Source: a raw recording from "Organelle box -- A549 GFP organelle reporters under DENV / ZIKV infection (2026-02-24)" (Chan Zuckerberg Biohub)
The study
Live A549 human lung adenocarcinoma cells, each well carrying one GFP-tagged organelle marker, were imaged in 3D every 6 h on a spinning-disk confocal in two uninfected wells, a Dengue-virus well and a Zika-virus well. Filming began a few hours after virus was added to the infected wells; no dose is given.

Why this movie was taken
It is one of 17 uninfected control fields for this marker (wells A4 and B4; this one is B4), a comparison for 9 Dengue and 9 Zika fields. It was not chosen for any event and may be uneventful. Left: GFP-tagged ATG101, a marker for autophagosome formation sites, as a maximum projection that may not span the cells' whole depth; gamma 0.7, fixed contrast, brightest parts can saturate. Right: label-free phase of the same field, one plane. 0.352 µm per pixel. Only 4 frames, at 0, 6, 12 and 18 h after the first, so cells can move, divide or detach unseen between frames. No correction for bleaching, drift or focus. Fields of one well may overlap and are not independent replicates.

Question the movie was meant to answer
Without virus, how are the GFP-ATG101 signal and the cells' number, shape and arrangement in phase, and does either change over 18 h?

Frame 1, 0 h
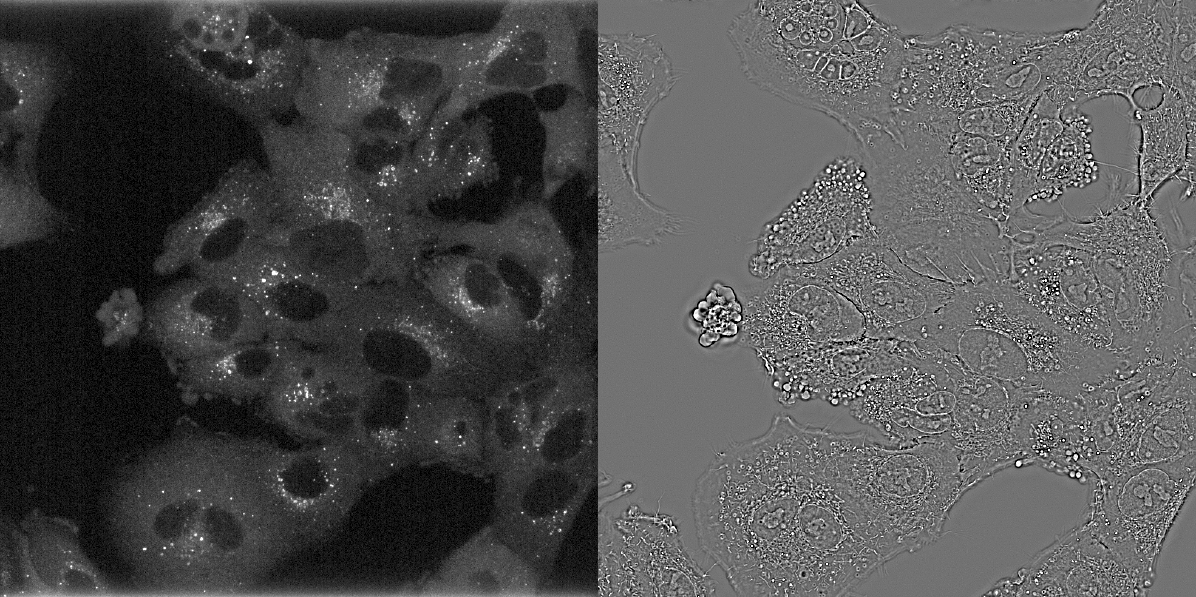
These uninfected A549 cells keep most of their ATG101 dispersed in the cytosol, with a smaller share in puncta, as expected of basal autophagy. ATG101 is known to bind and stabilise ATG13 within the ULK1 complex, with ULK1 and FIP200. In fed cells mTORC1 restrains this complex; when restraint eases, it gathers at ER-associated sites and starts autophagosomes. The control asks how much of this occurs without virus, since flaviviruses remodel ER membranes and interact with autophagy.

At this first time point nuclei exclude most of the GFP-ATG101, standing out as dark ovals in a hazy cytoplasm. Puncta differ in number and brightness between neighbours and often cluster beside the nucleus. Some are probably initiation sites, but the larger, brightest ones could be protein aggregates or autofluorescent lysosomes, and a single frame cannot show turnover.

Most cells, with roughly 28 nuclei in view, are flat and adherent in a patchy sheet that leaves about a fifth to a third of the substrate bare. One large cell at the lower edge appears to have two nuclei. At the top lies a multinucleate cell, or two overlapping cells: round, GFP-excluding bodies of about 4 to 8 µm surround a lobed nucleus, and most hold a nucleolus-like grain in phase, so they are probably micronuclei rather than vacuoles. Several cells bleb along their free margins, and one beside the sheet has shrunk into a cluster of blebs, probably dying by apoptosis. Stress, abnormal nuclei and death therefore occur here without virus.

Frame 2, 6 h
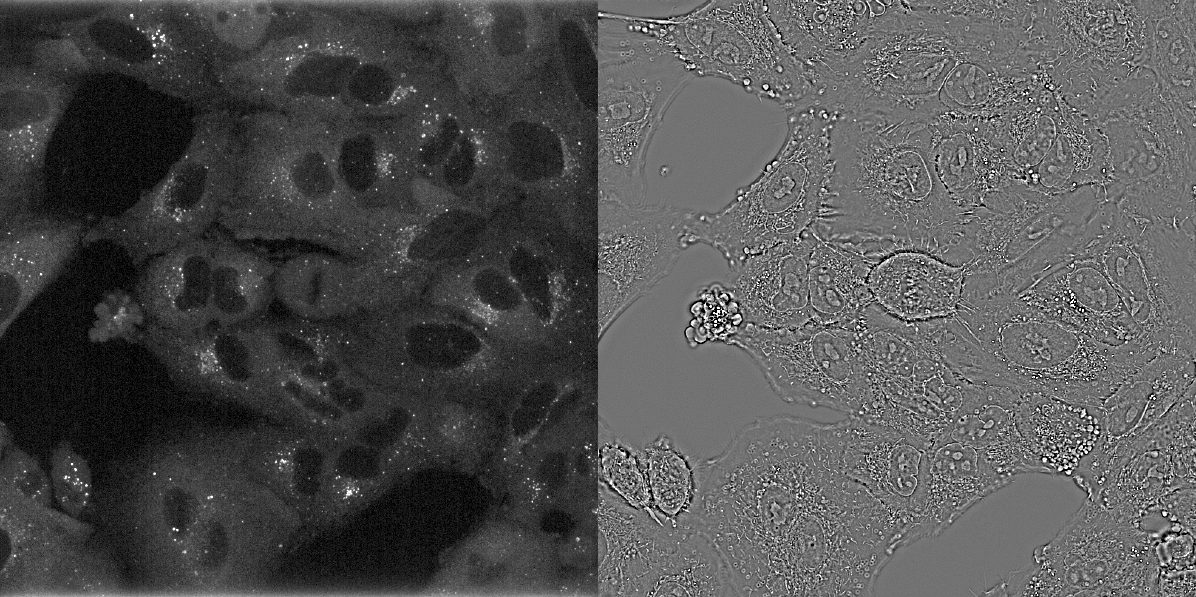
These uninfected cells are proliferating and spreading, with roughly 37 nuclei now in view. Near the centre, one cell has rounded up in mitosis: GFP-ATG101 fills its cytoplasm but is excluded from a narrow bar, matching a metaphase plate seen in phase. It holds only a few faint puncta. Other work disagrees on what this would mean: live imaging of omegasome markers found autophagosome synthesis repressed in mitosis through CDK1 (PMC7138195), whereas CDK1 phosphorylation of ULK1 and ATG13, diffuse in mitotic HeLa cells, was reported to promote mitotic autophagy (PMC7282624). Rounding also shifts puncta out of focus, so one cell cannot decide. Beside it, two mirror-image cells with curved nuclei and puncta on their outer sides lie where a cell with one nucleus lay at 0 h and are probably its daughters; the compact pair at the lower left may be another, though neither division was caught.

The sheet has closed the upper-right gap and narrowed the left one. Several margins bleb less, so much of the earlier blebbing was probably reversible, but a cell beside the lower gap now blebs strongly. The shrunken cell remains blebbed and keeps nearly all its GFP, so its membrane has probably not ruptured.

Perinuclear ATG101 clusters persist, but large bright puncta around the centre are fewer. Across the field the number of bright puncta is unchanged while covered area and nuclei have grown, so puncta fall from about 17 to 14 per 1000 µm² of cell. The cytosolic pool and puncta sharpness hold, so bleaching or defocus alone is unlikely; spreading, cell exchange or less initiation could explain it.

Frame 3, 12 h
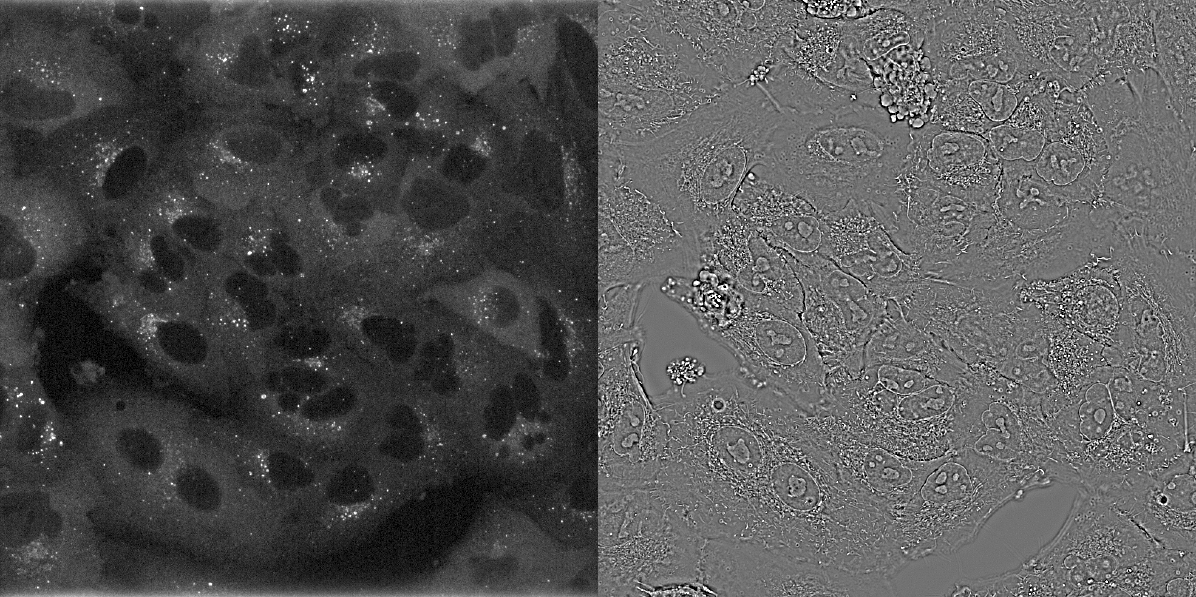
The uninfected sheet keeps growing and spreading: cells now occupy the upper-left gap and have narrowed the lower-left one to a small pocket, a separate lower gap is still open, and nuclei, roughly 43 in view, pack more closely in the middle. The metaphase cell is no longer rounded, so it probably divided and its daughters reflattened, though they cannot be picked out. The large cell near the bottom still holds two nuclei in one cytoplasm, supporting a stable binucleate state. A cell at the right has small, round GFP-excluding bodies beside larger nuclei, probably micronuclei, a sign of faulty chromosome segregation.

Cell damage continues alongside growth. The blebbed body on the sheet edge lies where the shrunken cell was at 6 h and matches its size, so the spreading sheet has probably reached that corpse, which has not been cleared. A smaller, dimmer blebbed body in the pocket is a fragment or a second corpse. A larger granular, blebbing mass has appeared near the top, probably another dying cell, although earlier marginal blebbing subsided; strong ATG101 puncta lie over it.

ATG101 keeps its cytosolic haze, dark nuclei and perinuclear puncta, at about 15 bright puncta per 1000 µm² of cell, much as at 6 h. Larger, brighter puncta at the left edge lie near where a compact cell carried similar ones at 6 h. This looks like cell-to-cell variation in basal autophagy or aggregates rather than coordinated induction.

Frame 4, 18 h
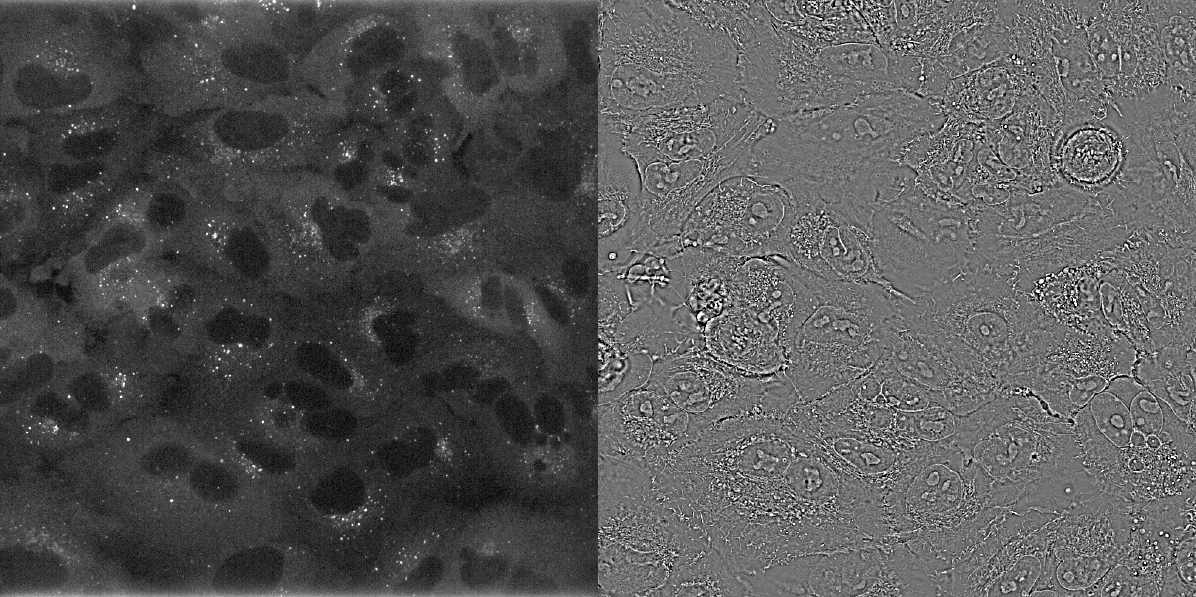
The uninfected sheet has become nearly confluent, with roughly 50 nuclei in view. Cells have spread into the last open substrate, so the lower gap is closed and only a sliver of the left pocket remains, beside dim, blebbed remnants. ATG101 keeps its cytosolic haze at an even level, with dark nuclei and uneven perinuclear puncta, but bright puncta are sparser, about 12 per 1000 µm² of cell against 15 at 12 h. This gives no sign that nutrient use or crowding has eased mTORC1 restraint. Fewer initiation sites per cell is one reading; newly arrived or dividing cells with few puncta is another. The strong puncta at the left edge are less conspicuous, which fits local variation, though cells also moved.

One cell at the upper right has rounded up in phase, to about 23 µm across. A central cluster of grains resembles chromosomes and favours mitosis, but GFP shows no excluded plate and detachment is possible. It has no matching bright GFP body, perhaps because it sits above the projected depth.

The blebbing mass near the top is gone, having detached, moved, recovered or been cleared. The earlier corpse still persists as a blebbed body beside a granular, bright-edged cell near the closing pocket. The large binucleate cell persists, and the cell at the right still carries round, membrane-bounded bodies of about 5 µm beside its nuclei, one with a nucleolus-like grain, as expected of micronuclei. Growth, abnormal nuclei and sporadic death thus continue here without virus; autophagic flux remains unmeasured.

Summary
These uninfected A549 cells run basal autophagy while they grow into a nearly closed sheet. ATG101, known to stabilise ATG13 in the ULK1 complex, stays mostly in the cytosol and largely outside nuclei. A smaller share forms puncta, often perinuclear, some of which are probably sites where autophagosomes begin.

At 0 h the cells form a patchy sheet with open gaps, several margins bleb, and one shrunken cell is probably apoptotic. By 6 h the sheet has spread, many margins have calmed, and a central cell is in metaphase, its GFP excluded from the chromosome plate. At 12 h that cell is no longer rounded, nuclei pack more closely, the spreading sheet has reached the old corpse, and a new blebbing mass suggests that death continues. By 18 h only a sliver of one gap remains, and another cell has rounded, probably for mitosis. Division, spreading and probably immigration outweigh sporadic death. ATG101 puncta vary among cells throughout and become sparser per cell, while the cytosolic haze holds.

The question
The movie answers this in part. All four frames show GFP-ATG101 as cytosolic haze of steady level with dark nuclei and uneven puncta. The number of bright puncta in view changes little (444, 435, 533 and 478), but they are spread over more cell: about 17, 14, 15 and 12 per 1000 µm² of covered area, with the largest drop by 6 h. Puncta stay equally sharp, so defocus is an unlikely cause. A second field of this well and one field of the other uninfected well also lose puncta density, by about 30 and 45 per cent, so a modest decline without virus is part of the baseline; it could come from spreading, cell exchange or less initiation. Large bright puncta are fewer around the centre at 6 h, partly recovering later, and locally prominent at the left edge at 12 h. Phase changes clearly: the open, patchy sheet at 0 h is nearly confluent at 18 h, with roughly 28, 37, 43 and 50 nuclei in view by hand count, less marginal blebbing and cells mostly flat. Occasional cells round up (6 and 18 h) or bleb and probably die (all frames). One field cannot represent the well, and puncta number does not measure autophagic flux.

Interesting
1. The metaphase cell at 6 h has few ATG101 puncta. Omegasome imaging elsewhere found autophagosome synthesis repressed in mitosis (PMC7138195), but another study reports that CDK1 phosphorylation of ULK1 and ATG13 promotes mitotic autophagy (PMC7282624), and rounding could hide puncta; confidence is low. Full-depth imaging every minute or so through division, with a chromosome dye and WIPI2 as a second early marker, would test it.

2. A large cell near the bottom appears to keep two nuclei from 0 to 18 h, consistent with an earlier failed cytokinesis or fusion. I am fairly confident it is binucleate, less so that it is the same cell throughout. Membrane and DNA labels with continuous tracking would show its origin and whether it divides again.

3. Cells with probable micronuclei occur without virus: one at the top at 0 and 6 h, another at the right at 12 and 18 h. Their round, sharply bounded bodies exclude GFP and several hold a nucleolus-like grain, which fits small nuclei better than vacuoles; micronuclei are known to form at mitotic exit from chromosomes or fragments left out of the main nuclei (PMC6505630). Another uninfected field also shows lobed and fragmented nuclei. Without a DNA stain, vacuoles are not excluded for every body. DNA and lamin labels would settle it, and counting such cells across control and infected fields would keep them from being mistaken for virus-induced vacuoles.

